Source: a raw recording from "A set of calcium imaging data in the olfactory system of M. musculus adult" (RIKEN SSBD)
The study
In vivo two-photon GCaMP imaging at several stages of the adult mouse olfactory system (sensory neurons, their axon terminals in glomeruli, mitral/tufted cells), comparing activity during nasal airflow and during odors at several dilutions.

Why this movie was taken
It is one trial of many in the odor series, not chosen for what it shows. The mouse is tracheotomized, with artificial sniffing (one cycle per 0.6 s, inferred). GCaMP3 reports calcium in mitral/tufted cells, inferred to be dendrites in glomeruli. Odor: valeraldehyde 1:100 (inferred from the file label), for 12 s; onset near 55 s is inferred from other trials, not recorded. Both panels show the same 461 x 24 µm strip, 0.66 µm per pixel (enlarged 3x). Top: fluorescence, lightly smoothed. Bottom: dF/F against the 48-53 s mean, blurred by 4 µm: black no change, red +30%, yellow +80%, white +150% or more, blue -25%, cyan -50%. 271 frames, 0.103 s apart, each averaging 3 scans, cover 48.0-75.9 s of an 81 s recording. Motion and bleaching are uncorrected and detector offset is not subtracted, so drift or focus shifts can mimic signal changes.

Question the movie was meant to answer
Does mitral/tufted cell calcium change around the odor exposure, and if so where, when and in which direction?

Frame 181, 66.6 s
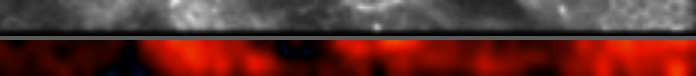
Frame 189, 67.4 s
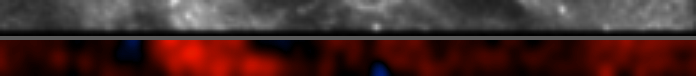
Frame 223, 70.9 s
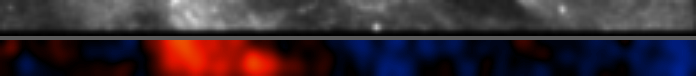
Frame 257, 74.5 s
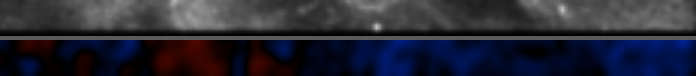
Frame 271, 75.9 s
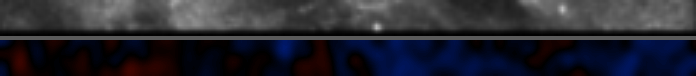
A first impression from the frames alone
One glomerulus responds more strongly after its neighbours' odor drive stops. Seen: after 66.9 s the central and end domains take no further pulses and reach baseline by about 67.7 s. The broad domain grows to about +60% at 68.6 s, above its preceding ten seconds, then declines over about five seconds in sniff-spaced pulses. Slow GCaMP3 decay cannot make pulses grow. Inference: falling odor concentration may relieve receptor saturation or block, neighbouring glomeruli may release it from lateral inhibition, or odor may desorb from nasal mucosa. Opposite changes in adjacent tissue argue against field-wide focus drift. According to the earlier notes, three other trials of the same odor repeat it.

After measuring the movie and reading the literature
One glomerulus fires on, later, after odor ends
When valeraldehyde stopped, neighbouring regions of one mouse's olfactory bulb fell quiet at once, but one region kept pulsing for about six seconds with each pulse about a fifth of a second later in the sniff (3 of 3 stable trials), and its average level rose in two of those three.

What is missing comes first. Blank air, weaker dilutions, an odor sensor, sensory-axon imaging and GABA block could not be run, so the cause below is inferred. All trials show one field in one mouse.

In this strip of mitral/tufted dendrites, valeraldehyde drives several domains with one calcium pulse per artificial sniff. At about 67 s the central and end domains fall to baseline or slightly below. A block about 60-90 µm wide to their left does not. In the main trial its average rises from 0.22 to 0.45 dF/F, reaches its maximum near 68.5 s and halves by 70.7 s. The first reader's event is real in this movie.

The claim that three other trials repeat it must be narrowed. The block outlasts its neighbours in 4 of 4 trials. But its sniff-average exceeds the preceding range clearly in trial 14, slightly in 15 and not at all in 11, and its peaks do so only in 14 among the three stable trials. Trial 12 shows a large rise but moves 6-7 pixels and starts rising before offset. Even in trial 14 the pulses themselves shrink; the level beneath them grows.

The repeatable feature was not mentioned. At offset the pulses jump 210-260 ms later in the sniff, in both patches, in 3 of 3 stable trials. Twenty-seven analysis settings agree, and synthetic traces without a shift give at most 56 ms. The sniff did not change: the central domain's faint airflow ripple has nearly the same phase before and after odor. The rise moves along with the peak.

My explanation (about 0.5) is that odor lingers and declines, and that this glomerulus is sensitive enough to follow it. Later pulses suit weaker drive (PMC12236928), and a rise as odor weakens suits glomeruli that respond less at high concentration (PMC11908152). Against it, trial 11 shows no rise and no further drift of phase, and during odor the block strengthens together with the end domain in 14 and 15 (rho 0.72 and 0.79), which does not suit strong saturation.

That positive co-variation also counts against release from neighbours' inhibition as the main cause (0.18). Odor pushed back in the outward half-cycle (0.2) would explain an abrupt jump. A valve pressure step activates lateral-bulb glomeruli (PMC6768483) and is not excluded.

The likely source, Iwata and colleagues 2017, was found only as a citation, so I cannot say whether it plots this. Activity after odor is known in kind (PMC3578271, PMC6768483). What is left as possibly new is the phase jump, in one domain of one animal.

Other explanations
(a) Release from lateral inhibition as main cause (0.18). For: the rise coincides with the neighbours' silence; earlier glomeruli can inhibit later ones (PMC12236928). Against: it needs residual drive for 6 s; it does not readily predict later-starting pulses; trial 11 has the same neighbour offset with no rise; during odor the domain and its neighbours co-vary positively in 14 and 15, and not significantly in 11 (rho -0.35, p 0.24); PMC8059884 found little evidence that suppression comes from lateral inhibition. Trial 12 does show opposing changes with the end domain (rho -0.79), but under motion. The needed test, GABA block, cannot be run.

(b) Residual odor reaching the epithelium at another time in the cycle, for example pushed back from nose or tubing on the outward half-cycle (0.2). For: one abrupt jump of about 0.35-0.4 cycle, with little further drift in trial 11. Against: further drift in 14 and 15; PMC4208450 says retronasal return does not pertain to inward-only artificial sniffing. The hardware is unrecorded.

(c) Pressure or flow step at the valve (0.06). Ventral-lateral bulb glomeruli respond to vacuum onset in clean air, dorsal ones do not (PMC6768483). Against: the central airflow ripple has nearly the same phase before odor and after it. The needed blank-air trial was not available.

(d) Intrinsic rebound or a true OFF circuit (0.05). OFF responses exist in 2% of glomerular regions (PMC3578271), but this domain also responds strongly during odor and stays sniff-locked.

(e) Motion, focus, bleaching, decay or processing (0.01 for trials 14, 15, 11). Could averaging or excerpting make it? Three-scan averaging gives 0.103 s frames, fine enough for a 0.6 s cycle. The 4 µm blur cannot create a block 60-90 µm wide or a phase absent from its neighbours. The fixed baseline sets level, not phase. No-shift synthetic traces do not reproduce the jump. The excerpt stops at 75.9 s, after the response has ended.

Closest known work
Nearest in mechanism: PMC11908152 (passages read). Mitral/tufted glomeruli often respond less at high than at middle concentration, linked to sensitivity. Left as new: the seconds after offset, and the change of sniff phase, neither found in the passages read.

Nearest in appearance: PMC6768483 (read). Sensory-axon glomeruli of the lateral bulb active after odor, traced to pressure change; not seen in the dorsal bulb. Left as new: sniff-locked continuation with a delay, in a domain that also responds during odor.

PMC3578271 (passages): OFF responses in 3% of responding juxtaglomerular cells and 2% of glomerular regions. No continued sniff-locked drive with changed phase in the passages read.

PMC8059884 (passages): diverse glutamate input, including slow return after offset; postsynaptic calcium follows it. No offset phase jump in the passages read.

PMC12236928 (passages): larger responses start earlier; early glomeruli inhibit later ones. Supports the delay reading and rival (a).

PMC8578712 (passages), PMC8127944 (passages) and PMC4208450 (passages): no matching result. PMC4585128 (offset terms searched, no match). PMC7335155 (passages): antagonism between odors, not washout.

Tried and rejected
Rejected: slow GCaMP decay (pulses continue and shift phase); motion or focus in 14, 15, 11; duplicate frames and saturation; colour-map error (gray panel agrees); a change of sniff clock (central airflow ripple keeps its phase from before odor to after); chance wander or detrending bias (31 ms within odor; no-shift synthetic at most 56 ms, and 27 settings agree). Tested and not supported in stable trials: domain and neighbours opposing each other cycle by cycle during odor. Trial 12 is not used for amplitude or phase size: it moves, and its jump depends on settings (118-260 ms). Could not be run: dilution series, blank air, odor sensor, sensory-axon imaging, GABA block. End-domain phase after offset is near noise. Two last searches were refused because none were left.

